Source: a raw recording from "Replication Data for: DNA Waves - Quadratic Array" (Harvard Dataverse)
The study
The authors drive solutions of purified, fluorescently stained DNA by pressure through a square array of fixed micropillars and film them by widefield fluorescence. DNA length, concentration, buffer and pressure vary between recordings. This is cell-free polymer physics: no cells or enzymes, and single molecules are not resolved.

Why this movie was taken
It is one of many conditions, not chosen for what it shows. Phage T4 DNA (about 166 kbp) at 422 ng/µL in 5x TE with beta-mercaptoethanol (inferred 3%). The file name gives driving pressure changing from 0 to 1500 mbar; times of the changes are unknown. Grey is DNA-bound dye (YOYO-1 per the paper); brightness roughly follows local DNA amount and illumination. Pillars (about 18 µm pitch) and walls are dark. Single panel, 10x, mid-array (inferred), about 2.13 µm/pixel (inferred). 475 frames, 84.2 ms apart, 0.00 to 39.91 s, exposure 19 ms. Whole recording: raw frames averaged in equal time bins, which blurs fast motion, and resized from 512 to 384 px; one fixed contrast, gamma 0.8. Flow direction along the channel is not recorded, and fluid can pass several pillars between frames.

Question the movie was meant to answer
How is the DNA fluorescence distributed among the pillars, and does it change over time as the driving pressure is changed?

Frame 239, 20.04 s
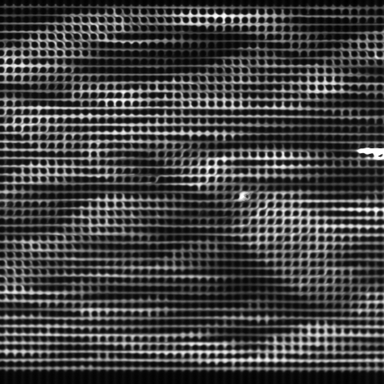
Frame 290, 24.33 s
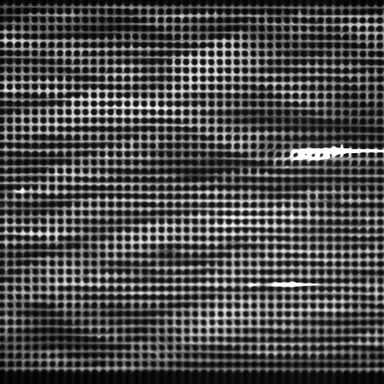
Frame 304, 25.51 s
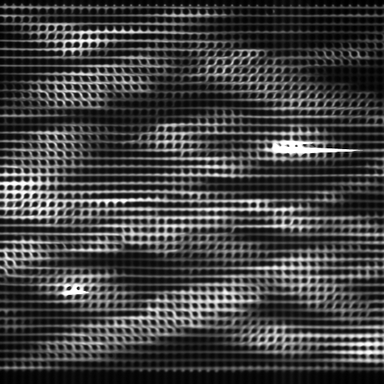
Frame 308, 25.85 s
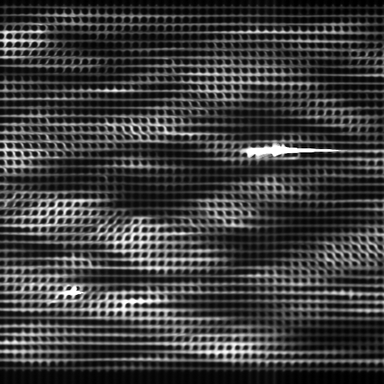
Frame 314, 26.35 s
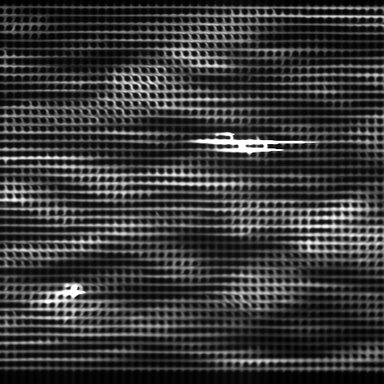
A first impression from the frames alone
Dense DNA clumps step sideways along the lean of the surrounding links, so the lean may trace oblique flow across the band. Seen: between 20.04 and 20.46 s the clump moves roughly three pillar columns downstream and two to three rows toward the lower wall. Links beside it lean in that same direction, across the slope of their band. Between 38.73 and 39.40 s the compact bundle again moves two to three columns downstream and one to two rows toward the lower wall, in a band with the same lean. The bundle released near 17 s shifts the other way, toward the upper wall, near links that appear to have the opposite lean. Inference: the mirror-image lean may be the path of liquid deflected as it crosses a band, rather than only tension in chains wrapped on pillars. Bands would then be layers that refract the flow, which gives a mechanical reason why lean and slope are always opposed. Only three markers support this, and snagging could bias them.

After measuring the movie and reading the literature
DNA clumps sidestep along leaning links in bands
Bright clumps of DNA pushed through a pillar grid mostly run straight, but when they change lanes they nearly always step the way the nearby DNA links lean (47 of 58 steps in three recordings, links next to the clump left out), so the lean probably shows where DNA is moving, though not yet where the liquid goes.

Two tests are missing: no bead or velocity map shows where the liquid goes, and no resistance was measured. What follows concerns DNA clumps in three recordings only.

Concentrated phage T4 DNA pushed through a square pillar array breaks into sloping bright bands, in which the DNA bridges between neighbouring lanes lean. The first reader saw a few bright clumps step sideways along that lean. The pixels bear this out: 3.1 columns and 2.2 rows for the mid-channel clump (frames 239-244), 2.1 columns and 1.1 rows for the later bundle (461-469), whose drift ended as the lean faded. The bundle released near 17 s shifted one row the other way amid weak opposite lean.

Every trackable clump was then compared with a signed lean index that is zero at rest and reverses in mirror images. Leaving out everything near the clump and using lean at the start of each step, 47 of 58 lane changes follow the lean: 19/25, 13/16 and 15/17. Including the clump's surroundings gives 24/25, 15/16 and 15/17, part of which is its own strands. Lean at other times gives about half on average. The 1000 mbar excerpt tests one direction only, and its single upward step went against. Many clumps in leaning regions hardly shift: 54 steps against 22 that follow, with none opposed and 10 running straight by more than a column. The clearest case is a clump that runs straight, meets a band and climbs along its links (0-2000 mbar). Frame averaging cannot explain the result, since raw 21 ms frames show it too.

Thus the lean probably marks oblique movement of DNA. Pulling by attached chains, or riding with the band, cannot be fully separated from carriage by liquid.

Refraction is less secure. Lean opposes band slope in all three movies (rho about -0.6), as textbook Darcy flow through resistive layers would give, and clumps turn toward the band normal in bright surroundings (29/38) but not dark ones (7/20), a post-hoc split. But links do not reverse in dark layers and clumps do not consistently slow where links lean. An elastic instability that sets both slope and flow direction explains the same facts.

The nearest paper opened, PMC10893274, says that the source paper showed flow shifting orientation locally at pillars, and describes synchronised orientation in wave peaks. Left as new are the lane-crossing clumps and the sign lock with band slope; the source paper itself could not be read. Sparse inert beads filmed inside bands of both slopes would decide.

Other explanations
(a) Clump tethered to stretched DNA and pulled along it, so its path shows chain tension and not liquid flow: not excluded, since every marker is DNA and snags. About 30% as a major contributor; overlaps with the main reading.
(b) Clump merely rides the moving band front along the band normal, the same direction as the lean: not cleanly excluded. Many steps exceed the fitted band motion and one clump entered from a straight lane, but the band fit is poor (R about 0.2-0.75) and has the aperture problem. About 15-20%.
(c) The clump's own strands make the lean: contributes (0.96, 0.94, 0.88 fall to 0.76, 0.81, 0.88 on the strict count), not sufficient. Lean at the landing site 120 ms earlier agrees in 0.72, 0.69, 0.88; 400 ms earlier 0.76, 0.50, 0.75.
(d) Known elastic switching of flow orientation at pillars sets band slope and lean together, without refraction: compatible with everything seen and more economical. About 60% for the cause of the lean.
(e) Tracking, drift, saturation, frame averaging: unlikely. Steps were viewed directly. The main and 0-2000 movies are time-bin averages, which smear a clump along its path and could inflate its own-strand lean; but the ring excludes the clump, and the 1000 mbar movie is consecutive raw frames at 19 ms exposure with the same sign (15/17). Resizing and gamma cannot reverse a sign; lean is zero at rest. The excerpt is 4.7 s, which is why it samples one lean sign.

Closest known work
Nearest: PMC10893274 (opened in parts: results, discussion, caption hits), same group, quadratic and hexagonal arrays, 100x polarisation. Same: flow and DNA orientation switch left/right and are synchronised in waves. Left as new: clumps as markers that change lanes with the lean (47/58 steps), and the sign lock between lean and band slope; neither is in the passages read.
PMC10603618 (opened in parts): mirrored waves with circular pillars, one dominant with triangles; no lane-crossing markers or link lean in the passages read.
PMC9611613 (opened, matching passages only): sideways instability of DNA streams in tilted (DLD) arrays; different geometry and concentration.
PMC6368571 (elastic Alfven waves; not opened): waves between two obstacles, no lattice.
A search for refraction of flow by permeability layers in pillar arrays found nothing on point; the law for Darcy flow is textbook knowledge.

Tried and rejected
Band-velocity fit to compare clump and band motion: poor fits and aperture problem, weak evidence only. Speed against |lean|: rho -0.13, +0.38, -0.29, no consistent slowing. Lean at the landing site 0.8-1.5 s before arrival: agreement 0.33-0.60, i.e. lost. Lean 1.0 s after, at the same site: 0.68, 0.60, 0.94; the last shows that lean is too persistent in the 1000 mbar excerpt for time shifts to be a good null. Whole-field velocimetry not attempted, since the lattice is static and band motion shows only its normal component (inference). First-draft headline of 24/25, 15/16, 15/17 replaced by the strict count.

